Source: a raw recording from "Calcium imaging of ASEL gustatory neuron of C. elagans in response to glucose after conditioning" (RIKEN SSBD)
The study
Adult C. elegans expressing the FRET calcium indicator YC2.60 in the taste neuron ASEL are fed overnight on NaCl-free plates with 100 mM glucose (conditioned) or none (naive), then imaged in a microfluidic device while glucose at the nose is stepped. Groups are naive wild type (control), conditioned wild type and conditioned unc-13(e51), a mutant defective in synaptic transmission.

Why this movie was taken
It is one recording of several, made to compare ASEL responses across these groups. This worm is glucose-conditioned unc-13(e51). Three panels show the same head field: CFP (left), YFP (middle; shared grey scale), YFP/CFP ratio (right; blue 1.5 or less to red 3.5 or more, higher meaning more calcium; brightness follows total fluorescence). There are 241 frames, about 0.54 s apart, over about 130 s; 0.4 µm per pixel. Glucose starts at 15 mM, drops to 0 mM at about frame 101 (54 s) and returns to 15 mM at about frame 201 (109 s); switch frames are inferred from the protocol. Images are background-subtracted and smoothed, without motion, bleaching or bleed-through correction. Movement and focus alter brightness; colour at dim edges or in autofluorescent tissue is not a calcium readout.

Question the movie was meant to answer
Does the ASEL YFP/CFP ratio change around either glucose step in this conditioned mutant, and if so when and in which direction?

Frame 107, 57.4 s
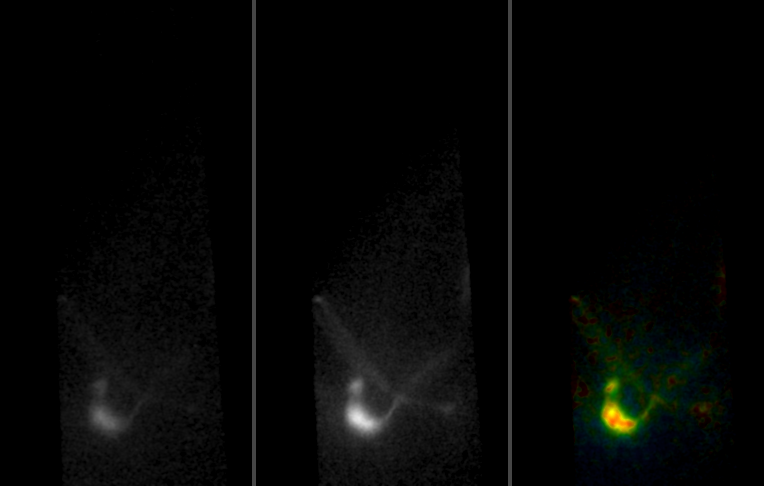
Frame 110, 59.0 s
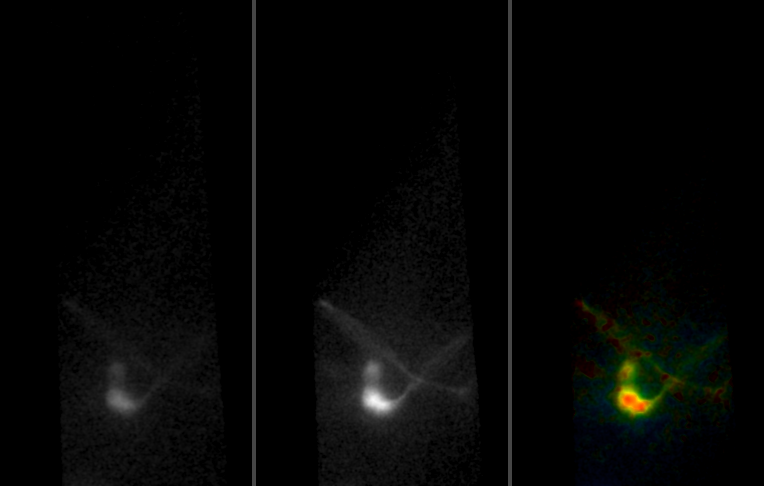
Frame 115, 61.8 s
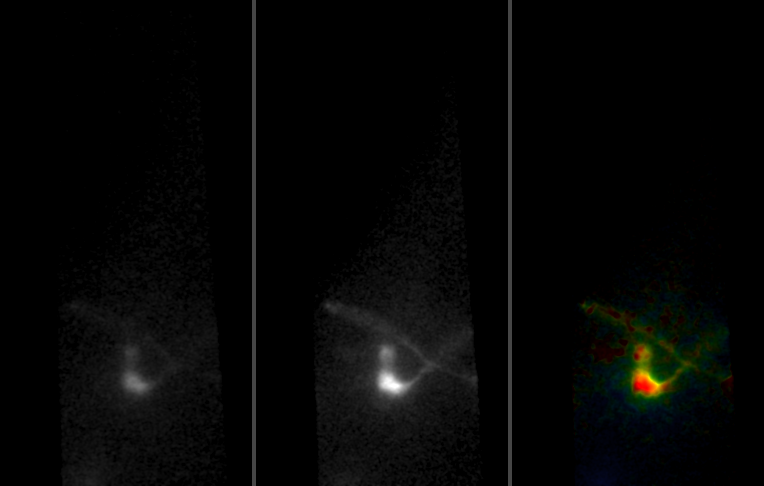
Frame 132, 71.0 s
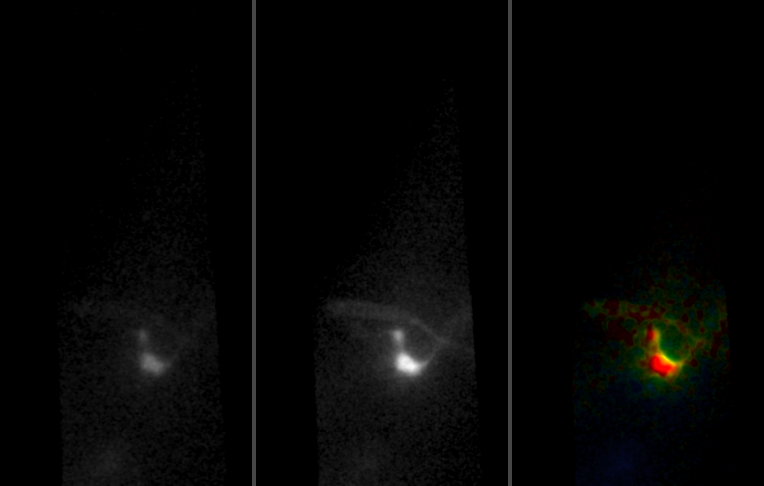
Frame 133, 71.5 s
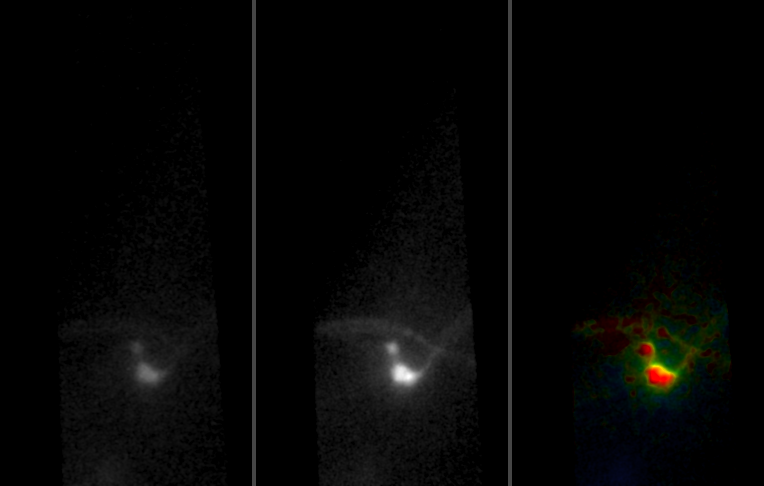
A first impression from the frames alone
ASEL is excited by glucose removal and quieted by its return in a conditioned unc-13 animal, the opposite sign to its known NaCl response. Frames and notes: the soma YFP/CFP ratio turns from about 2.15 at 54.2 s to about 3.2 by 57.4 s, stays at about 3 or above until 108.9 s, then falls to about 1.75 by 123 s. CFP and YFP move in opposite directions at both steps, so motion is a poor explanation. Established: ASEL is usually excited by rising NaCl, and unc-13 severely impairs synaptic vesicle release. Inference: the drive is probably received in ASEL itself, through glucose-dependent inhibition, an osmotic drop or a flow cue. Earlier comparison also found rises in two naive companions, so conditioning is not needed for the rise itself.

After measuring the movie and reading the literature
Removing glucose excites ASEL: already published
When glucose is taken away from the nose of this sugar-fed worm, which releases neurotransmitter poorly, its left salt-taste neuron becomes active within about two seconds and quiets when glucose returns; six of seven worms measured showed the rise, and the study behind the movie has already published it.

The tests that would show glucose itself is the cue, or that ASEL senses it, could not be run: no identical-buffer or osmotic-substitute switch and no peptide, gap-junction or transduction mutants are in this dataset. One of four unc-13 worms (no. 5) did not respond.

In the movie in question the event is real. The ASEL soma ratio goes from 2.14 at frame 101 to 3.02 at frame 105, peaks at 3.43, stays near 3 and falls to about 1.75 after glucose returns. The rise and the fall are each the largest of 171 windows away from the switches. The smaller patch and the process carry the same change. CFP falls at the rise while YFP is first nearly flat, so the channels are only clearly opposed over the longer window and at the return. The worm moves at the switch, but larger movements elsewhere do not raise the ratio. The baseline drifted up and bumped at frame 96.

The rise repeats in 6 of 7 worms: 3 of 4 unc-13, both naive and the one conditioned wild type, at frames 102-103. The average over seven peaks exactly at the switch. The fall is weaker: it is the sharpest event in 3 of 7, and in unc-13 no. 6 the ratio was already declining before glucose returned. Spontaneous transients can be as tall as the response (naive WT 5).

Biologically, ASEL behaves as a glucose-OFF cell. Survival of the response in 3 of 4 unc-13 worms, and in the paper's group of 12, makes dependence on UNC-13-mediated transmission unlikely. Reception in ASEL is an inference. The osmotic rival is weakened by adjustment of the buffer to 350 mOsm with glycerol, and a flow cue by the paper's finding that ASER does not respond; neither is excluded.

It is not new. PMC10503759, the source paper, states the rise in its abstract and reports the sustained high calcium, the drop on return, the unc-13 result, the conclusion about synapses and the peptide caveat. It also draws the contrast with Na+, and cites work in which ASEL shows little or no Na+ response after growth without NaCl, so the sign contrast compares worms with different diets. What is left is variation between individual waveforms, most likely ordinary.

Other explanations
1. Motion, focus, bleaching or display. For: the worm moves at the switch, and YFP barely rises in the first seconds. Against: larger movements elsewhere do not raise the ratio; CFP and YFP are opposed at the return; the same onset appears in five other worms. About 3%.
2. Osmotic change. For: removing 15 mM glucose changes osmolarity if uncorrected. Against: Methods adjust the imaging buffer to 350 mOsm with glycerol, though they do not say each solution was matched separately. A glycerol rise would then replace glucose and is itself uncontrolled. About 10%.
3. Flow or valve cue. For: no identical-buffer switch found. Against: the two switches give opposite outcomes in this movie, and the paper reports no ASER response, which argues only indirectly. About 6%.
4. Peptide, gap-junction or residual vesicle release from another cell. For: unc-13 does not remove these, and the authors leave peptides open. Against: onset about 1 s, which does not exclude gap junctions. Untested. About 25%.
5. Spontaneous event coinciding with the switch. For: a bump at frame 96 here, large transients in naive WT 5 and unc-13 nos. 2 and 5. Against: 6 of 7 rise at frames 102-103, each the largest of its movie's windows. About 1% for the rise. For the fall in movies other than the three clear ones, spontaneous decay is not excluded.

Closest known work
PMC10503759 (opened; the source, and the nearest). Same: indicator, cell, protocol, genotype, direction, drop on return, unc-13 comparison, inference about synapses, sign contrast with Na+. Differs: it reports group averages; what is left here is only the variety of single-animal waveforms.

PMC6333676 (opened, passages). Same: states that ASEL is activated by NaCl increases; uses an unc-13 mutant. Differs: salt not sugar, and in the passages read unc-13 is tested on AIB, not ASEL.

PMC8429449 (not opened; abstract). ASE and ASH imaging in NaCl plasticity with cell-autonomous mechanisms; salt not glucose.

PMC6401061 (not opened; abstract). NaCl at the nose evokes all-or-none, EGL-19-dependent depolarisation in ASEL; salt not glucose.

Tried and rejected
- Background light: ring subtraction kept the step.
- Repeated frames: none. Clipping: few pixels and the wrong direction. Field edge: soma inside.
- Motion: largest movements away from the switches do not raise the ratio.
- Raw-data processing: masking averages the soma over one plane, and smoothing, alignment and background subtraction are the same at all frames, so they cannot create a step at the switch frame in six movies; the patch and process agree. My gamma inversion affects absolute ratios, not timing. No frames were dropped. Missing bleed-through correction can alter size, not timing.
- My first claim that the fall repeats with the rise: rejected. It is the sharpest event in only 3 of 7.
- Effect of conditioning: not testable with two naive and one conditioned wild type; the paper has the group test.
- Searches for another glucose-OFF ASEL report or an osmotic account found only the source paper.

